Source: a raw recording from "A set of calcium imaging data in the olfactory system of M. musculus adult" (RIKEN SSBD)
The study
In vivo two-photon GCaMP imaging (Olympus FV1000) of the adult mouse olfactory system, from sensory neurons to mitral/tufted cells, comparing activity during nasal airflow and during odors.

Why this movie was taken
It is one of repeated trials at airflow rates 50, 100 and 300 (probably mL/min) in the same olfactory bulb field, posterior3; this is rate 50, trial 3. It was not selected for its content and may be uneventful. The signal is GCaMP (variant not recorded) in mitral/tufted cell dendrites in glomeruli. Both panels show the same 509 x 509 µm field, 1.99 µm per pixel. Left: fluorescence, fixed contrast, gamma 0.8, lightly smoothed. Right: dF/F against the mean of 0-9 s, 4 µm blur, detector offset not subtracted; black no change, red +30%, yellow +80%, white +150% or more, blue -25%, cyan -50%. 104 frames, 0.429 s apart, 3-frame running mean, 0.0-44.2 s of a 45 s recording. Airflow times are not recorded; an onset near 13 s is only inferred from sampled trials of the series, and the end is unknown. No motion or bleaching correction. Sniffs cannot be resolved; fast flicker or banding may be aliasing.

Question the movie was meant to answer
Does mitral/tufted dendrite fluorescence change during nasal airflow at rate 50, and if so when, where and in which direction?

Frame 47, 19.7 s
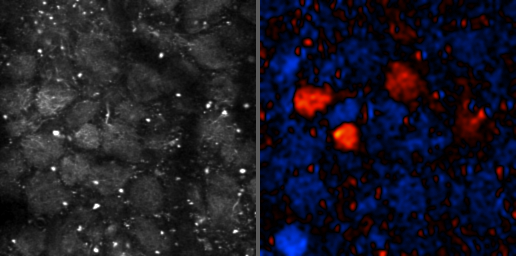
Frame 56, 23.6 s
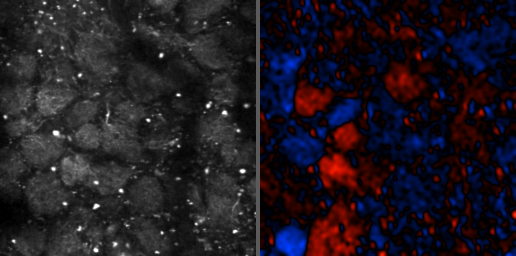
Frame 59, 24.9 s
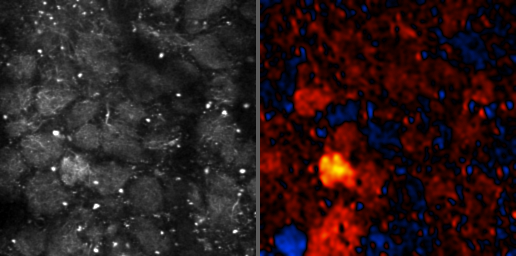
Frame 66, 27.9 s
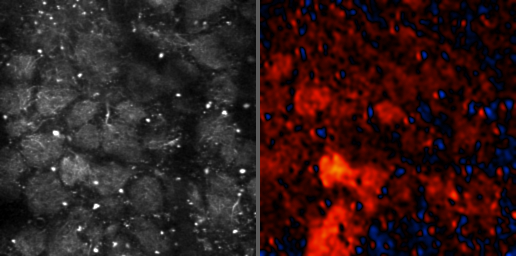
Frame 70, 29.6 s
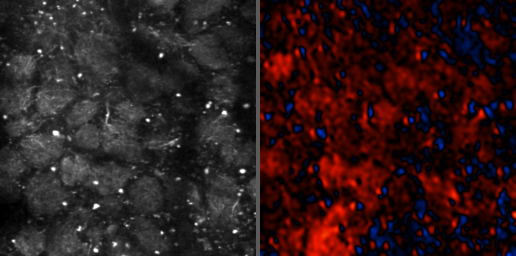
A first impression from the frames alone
A glomerulus with a weak, brief ON burst peaks about 12 s later, near the probable end of flow. In the frames this tuft joins the 13.7-14.2 s response only at about 30%, quiets, starts climbing near 22.3 s, passes 40% by 24.0 s, peaks near 80% at 25.3 s and fades past 29 s. This is not slow decay of its ON response. An OFF response, removal of inhibition, or late recruitment by external tufted cells could produce it. The notes report the same late peak in repeat trials. The climb begins slightly before the inferred end of flow (about 23.5 s), so a pure offset trigger is not settled.

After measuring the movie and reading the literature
One smell-map unit lights up when airflow stops
In a mouse's smell centre, one small cluster of nerve-cell branches barely reacts when air starts flowing through the nose but lights up strongly about ten seconds later, at the moment the flow appears to stop, in all six recordings checked.

What cannot be tested comes first: no trial varies flow duration, none lacks flow, and no stimulus log or axon imaging is available for this field. The claim below covers one glomerulus in one field, in six trials.

Mitral and tufted cells of one glomerulus share a dendritic tuft, so a glomerulus reads out one receptor channel. Most tufts here brighten for a few seconds when flow begins. One does the reverse. In the main movie it rises to 0.42 at 14.2 s, falls to -0.09, then climbs to 0.98 at 25.3 s and decays over about three seconds. Noise is 0.047, drift at most one pixel, and the signal is confined to the tuft and unsaturated. The running mean blurs timing by 0.43 s but cannot make such a peak. Part of the early burst is shared diffuse light: surround subtraction nearly abolishes it at 300 and in one of two trials at 100.

The late peak appears in 6 of 6 trials at three flow rates, always at 25.3 s. Of 24 hand-placed tufts only the target and a fainter one at the left edge exceed their own ON response in all six; both were known beforehand. With the target and its neighbours masked, the rest of the field changes again at 24.0-24.9 s in every trial, clearly in five and weakly in 100_3. In the one rate-300 trial three glomeruli active through flow collapse at 23.4-24.2 s. The simplest reading is that a roughly 10 s flow ends there and the target responds to its end. I put this at 80%.

Against it, the target begins to rise about one second before that event in two of three rate-50 trials, more than averaging explains. A slow recovery during flow may therefore add to the response, and a fixed delay from onset is not formally excluded.

The cause is untested. Simple release from the bright neighbour predicts the largest OFF at 300, where the neighbour falls by 1.56; instead it is 0.68 there and 0.82-1.03 at 50, where the neighbour hardly changes (one trial at 300). Rebound fits the left-edge tuft, which is suppressed during flow, but the target shows no raw dip at 300. Sensory input at flow cessation remains possible.

The nearest paper opened, PMC3578271, found OFF responses to odour in 2% of responding glomerular regions and proved them by varying duration. New here is only airflow as the stimulus and mitral/tufted dendrites as the site. The likely source paper and the main airflow-pattern paper could not be read. This is a new case of a known kind; variable flow duration with axon imaging would decide it.

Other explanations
Two questions are kept apart.

A. What is it locked to?
1. Flow offset: about 80%.
2. A fixed ~10 s delay from onset, slow late recruitment, or escape from suppression during flow: about 17%. For: identical delay in 6/6 and an early climb in 2 of 3 rate-50 trials. Against: the steep rise coincides with a field-wide event and, at 300, with other glomeruli collapsing. Not excluded, because flow duration is constant.
3. Motion, focus, bleaching, splice or a spontaneous event: about 3%. Against: a check drift, a check localisation, 6/6 repeats at the same time.

B. If OFF, what drives it? Untested; rough shares.
1. Sensory input at flow cessation (pressure change, resumed breathing, room odour returning): about 35%. For: fast rise. Against: no axon data.
2. Rebound from inhibition within the glomerulus: about 30%. For: a dip of -0.06 to -0.09 in the five trials at 50 and 100, and the second OFF tuft is suppressed first. Against: no dip at 300 (+0.02) yet an OFF of 0.68; diffuse excitation could hide one, and after surround subtraction a -0.05 trough appears.
3. Release of lateral inhibition from bright neighbours: about 20%. Against its simple form: the adjacent central tuft falls by 1.56 at 300 but changes only -0.10 to +0.09 at 50, yet the OFF is smaller at 300 (one trial at 300).
4. Other: about 15%.

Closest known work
Nearest: PMC3578271 (passages opened), mouse bulb two-photon calcium imaging. OFF cells were verified by varying odour duration; 3% of responding juxtaglomerular cells and 2% of 91 responding glomerular regions were OFF; 4/7 inhibited neurons rebounded after odour. Same: a rare, glomerulus-sized OFF calcium signal. Differs: odour, dye-loaded mixed neuropil, and a duration test. Left as new here: airflow as the stimulus, mitral/tufted GCaMP, and an OFF size that does not grow with rate.

PMC12506969 (passages opened): airflow discrimination in mice; cites Iwata 2017 and Wu 2017. No OFF glomerulus in the passages read.

PMC3027679 (passages opened): deodorised air and flow rate in rat. No offset response in the passages read.

PMC13116878 (passages opened): cites airflow responses in about 50% of glomeruli for sensory axons and 80% for mitral dendrites. No offset response in the passages read.

PMC8059884 (passages opened): mitral/tufted suppression mostly mirrors glutamate input; odour, not flow.

PMC6596515 (Wu 2017, airflow patterns in the bulb): not in the open collection, not read.

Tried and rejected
- Motion, drift, saturation, splice: rejected.
- Spread from neighbours: the target is a local maximum and surround subtraction strengthens the late peak.
- Whether the second field-wide event is just the target itself: no. With the target and two neighbours masked it remains in 5/6 at z > 4, and is weak (3.3) in 100_3.
- The broad tuft below (x 75, y 228): slower, climbs early, lost at 300 (step 0.01), so not the same response.
- Release of inhibition in proportion to the neighbour's fall: does not fit the rate comparison, with one trial at 300.
- A real ON burst at all rates: not upheld at 300 or in 100_4 after subtraction.
- My first draft said the early lead was less than one frame or so; a check shows about 1 s in 2 of 3 rate-50 trials, so the claim was narrowed and its probability lowered.
- One script stopped on an index error after printing the target rows; rewritten in a check.

